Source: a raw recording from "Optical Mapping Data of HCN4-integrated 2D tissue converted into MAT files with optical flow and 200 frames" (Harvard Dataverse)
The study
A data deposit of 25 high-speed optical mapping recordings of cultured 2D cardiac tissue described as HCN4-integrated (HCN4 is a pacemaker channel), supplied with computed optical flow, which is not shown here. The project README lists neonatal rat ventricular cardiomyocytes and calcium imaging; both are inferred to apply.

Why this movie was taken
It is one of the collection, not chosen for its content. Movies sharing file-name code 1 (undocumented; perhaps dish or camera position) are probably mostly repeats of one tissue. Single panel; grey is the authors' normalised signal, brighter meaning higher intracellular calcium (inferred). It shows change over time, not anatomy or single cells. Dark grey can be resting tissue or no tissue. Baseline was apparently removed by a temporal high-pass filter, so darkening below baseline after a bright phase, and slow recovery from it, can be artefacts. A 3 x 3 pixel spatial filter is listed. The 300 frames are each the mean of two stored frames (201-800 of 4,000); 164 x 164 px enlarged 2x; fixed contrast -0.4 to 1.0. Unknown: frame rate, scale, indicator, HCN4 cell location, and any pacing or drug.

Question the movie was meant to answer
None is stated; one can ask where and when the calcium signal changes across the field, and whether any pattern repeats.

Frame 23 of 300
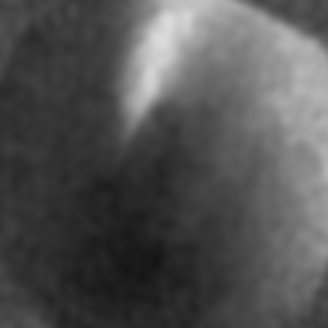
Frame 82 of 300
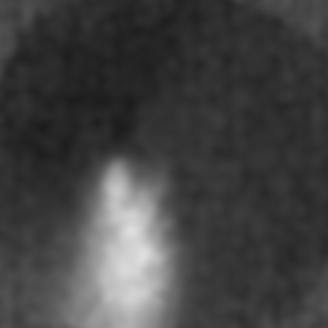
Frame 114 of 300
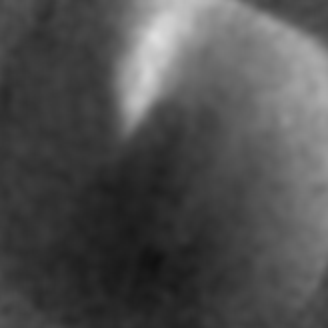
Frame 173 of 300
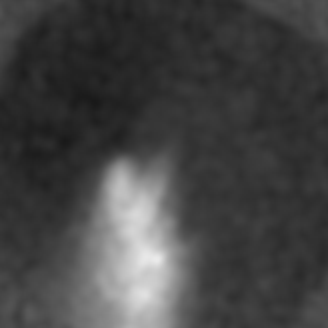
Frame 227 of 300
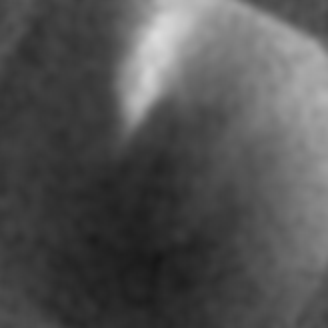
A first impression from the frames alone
Cells along the line of block keep raised calcium after their neighbours decline, and part of the line rises twice per lap. Seen: the front halts on the same slant each lap. A thin strip along it stays at intermediate or high calcium (frames 43, 112, 180, 223, 248, 291) while cells just behind it fall. The far flank then forms a band whose inner border follows the same slant (1, 69, 137, 227). The notes record two small rises per lap on the cells nearest the pivot. Known: double responses occur along functional lines of block. Inference: the strip could be cells activating late as the front creeps toward the line. It could also be near-flank cells held depolarised by electrotonic current when the far flank fires, or optical blur summing two flanks. A second calcium release in the same cell would be the more unusual case.

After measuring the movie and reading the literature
Double calcium rise where spiral-wave flanks meet
In cultured heart tissue carrying a rotating wave, a strip about four pixels wide along the line the wave cannot cross shows two weak calcium rises per lap, which can largely be rebuilt by adding the signals of its two sides, although cells that really fire twice were not ruled out.

What could not be settled comes first. The claim that the double rise is a mixture of two single transients needs cell-scale imaging, a measured blur and voltage, none available. A synthetic strip that truly fires twice was fitted by the single-release model almost as well (core R2 0.977). Double firing is therefore not excluded.

The tissue carries one stable rotating calcium wave, period 22.63 frames. Left of centre the wave turns around a short slanted line. Lower-right tissue fires first; upper-left follows about 5 frames later at the top of the line and 9 near the pivot.

The observation is real. At one site near the pivot, 27 peaks occurred in 13.3 laps, at alternating intervals of 13-15 and 8-9 frames. In all, 46 pixels, a zone of about 14 by 4, rise twice in the lap average. Further up there is one broad hump, 5-8 frames wide against about 4.2 in the neighbours. The strip is late, broad and weak, not high in calcium.

Adding one ordinary transient from each flank, with free lags, explains at least 90% of the trace at 46 of 46 pixels and 95% at 22 of 46. Two traces from one flank do so at 3 and 1 of 46. With no lag, only 7 of 46 reach 95%, so blur alone is not enough. The needed delay is within 2 frames but uneven: 27 of 46 pixels show it without a contrary lag. Slowing of the front near the line is my inference from that.

The double rise appears in all three other movies opened, mainly at their own pivots, perhaps two tissues in total. In rec1210, apparently the same tissue, 0 of these 46 pixels rise twice and their amplitude is normal, so the line is functional. The mixing account is weaker in rec1210 and rec1212, with 22 of 46 sampled pixels at 95% each and often implausibly large lags.

Processing could contribute. The spatial filter and optics blur by about 1.6-2.8 pixels, comparable to the strip. Pair averaging broadens peaks but cannot create two per lap. The temporal filter, if linear and uniform, treats both flanks alike; per-pixel normalisation could alter amplitudes. The two-tone pattern follows the pivot, so excerpting or splicing is not the cause. My lap averaging is not either, since raw traces show it.

No paper accompanies the record. The nearest, PMC6004038, already reports calcium transients at twice the rotation rate in line-of-block cells and argues for true double firing. What is left is another tissue at lower resolution.

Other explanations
1. Cells in the strip really release calcium twice per lap: about 18%. Reported in HL1-6 cells. Not excluded: the synthetic test shows almost no power against it.
2. Pure blur with no local change (the reader's refuter): about 5%. It gives two peaks in some cuts but comes out against the data: 7 of 46 pixels at zero lag, core R2 0.50-0.93 on five cuts. Wrong extrapolation of front timing could inflate the misfit.
3. Near-flank cells held up by electrotonic current: about 5%. It predicts prolonged transients; unbroadened lagged components fit the upper line at R2 0.99, but without voltage it is untested.
4. Filter, splice or noise artefact: about 1%. Phase-locked each lap and moves with the pivot.
5. Fixed scar or gap: about 1%. Amplitude at these 46 pixels is normal (1.04 against 1.02) in rec1210, apparently the same tissue.

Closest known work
PMC6004038 (opened, passages read): re-entry in HL1-6 atrial monolayers with calcium imaging at cell scale. Same: thin lines of functional block; opposite sides out of phase; a cell in the line shows calcium transients at double the rotation rate, in step with both sides. They repeated the analysis on smaller regions to argue against overlap. Differs: cell type and scale, and they favour true double firing, which this recording cannot test. Left as new: only another tissue and the pixel counts.
PMC8494009 (opened, passages read): phase defect lines at block with a finite smoothed boundary layer; a modelling framework, no calcium double rise in the passages read.
PMC6195347, PMC8718715, PMC11351629 (not opened; abstract openings): spiral cores, rotor mapping and calcium spirals; no double rise in the openings shown.

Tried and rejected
Strict sharp-step blur as the full account: rejected. Single time-shifted transient: 0 of 46 pixels at R2 >=0.95. Fixed anatomical line: rejected using rec1210. My earlier claim that both fronts are late everywhere: narrowed. My earlier 85% for mixing: lowered after the synthetic double-firing test. A narrow lag grid failed in rec1210 and rec1212 and was widened, at the cost of large lags. The slowing/gain model has six parameters (blur fixed), some at their bounds. A check crashed and was rerun as a check.

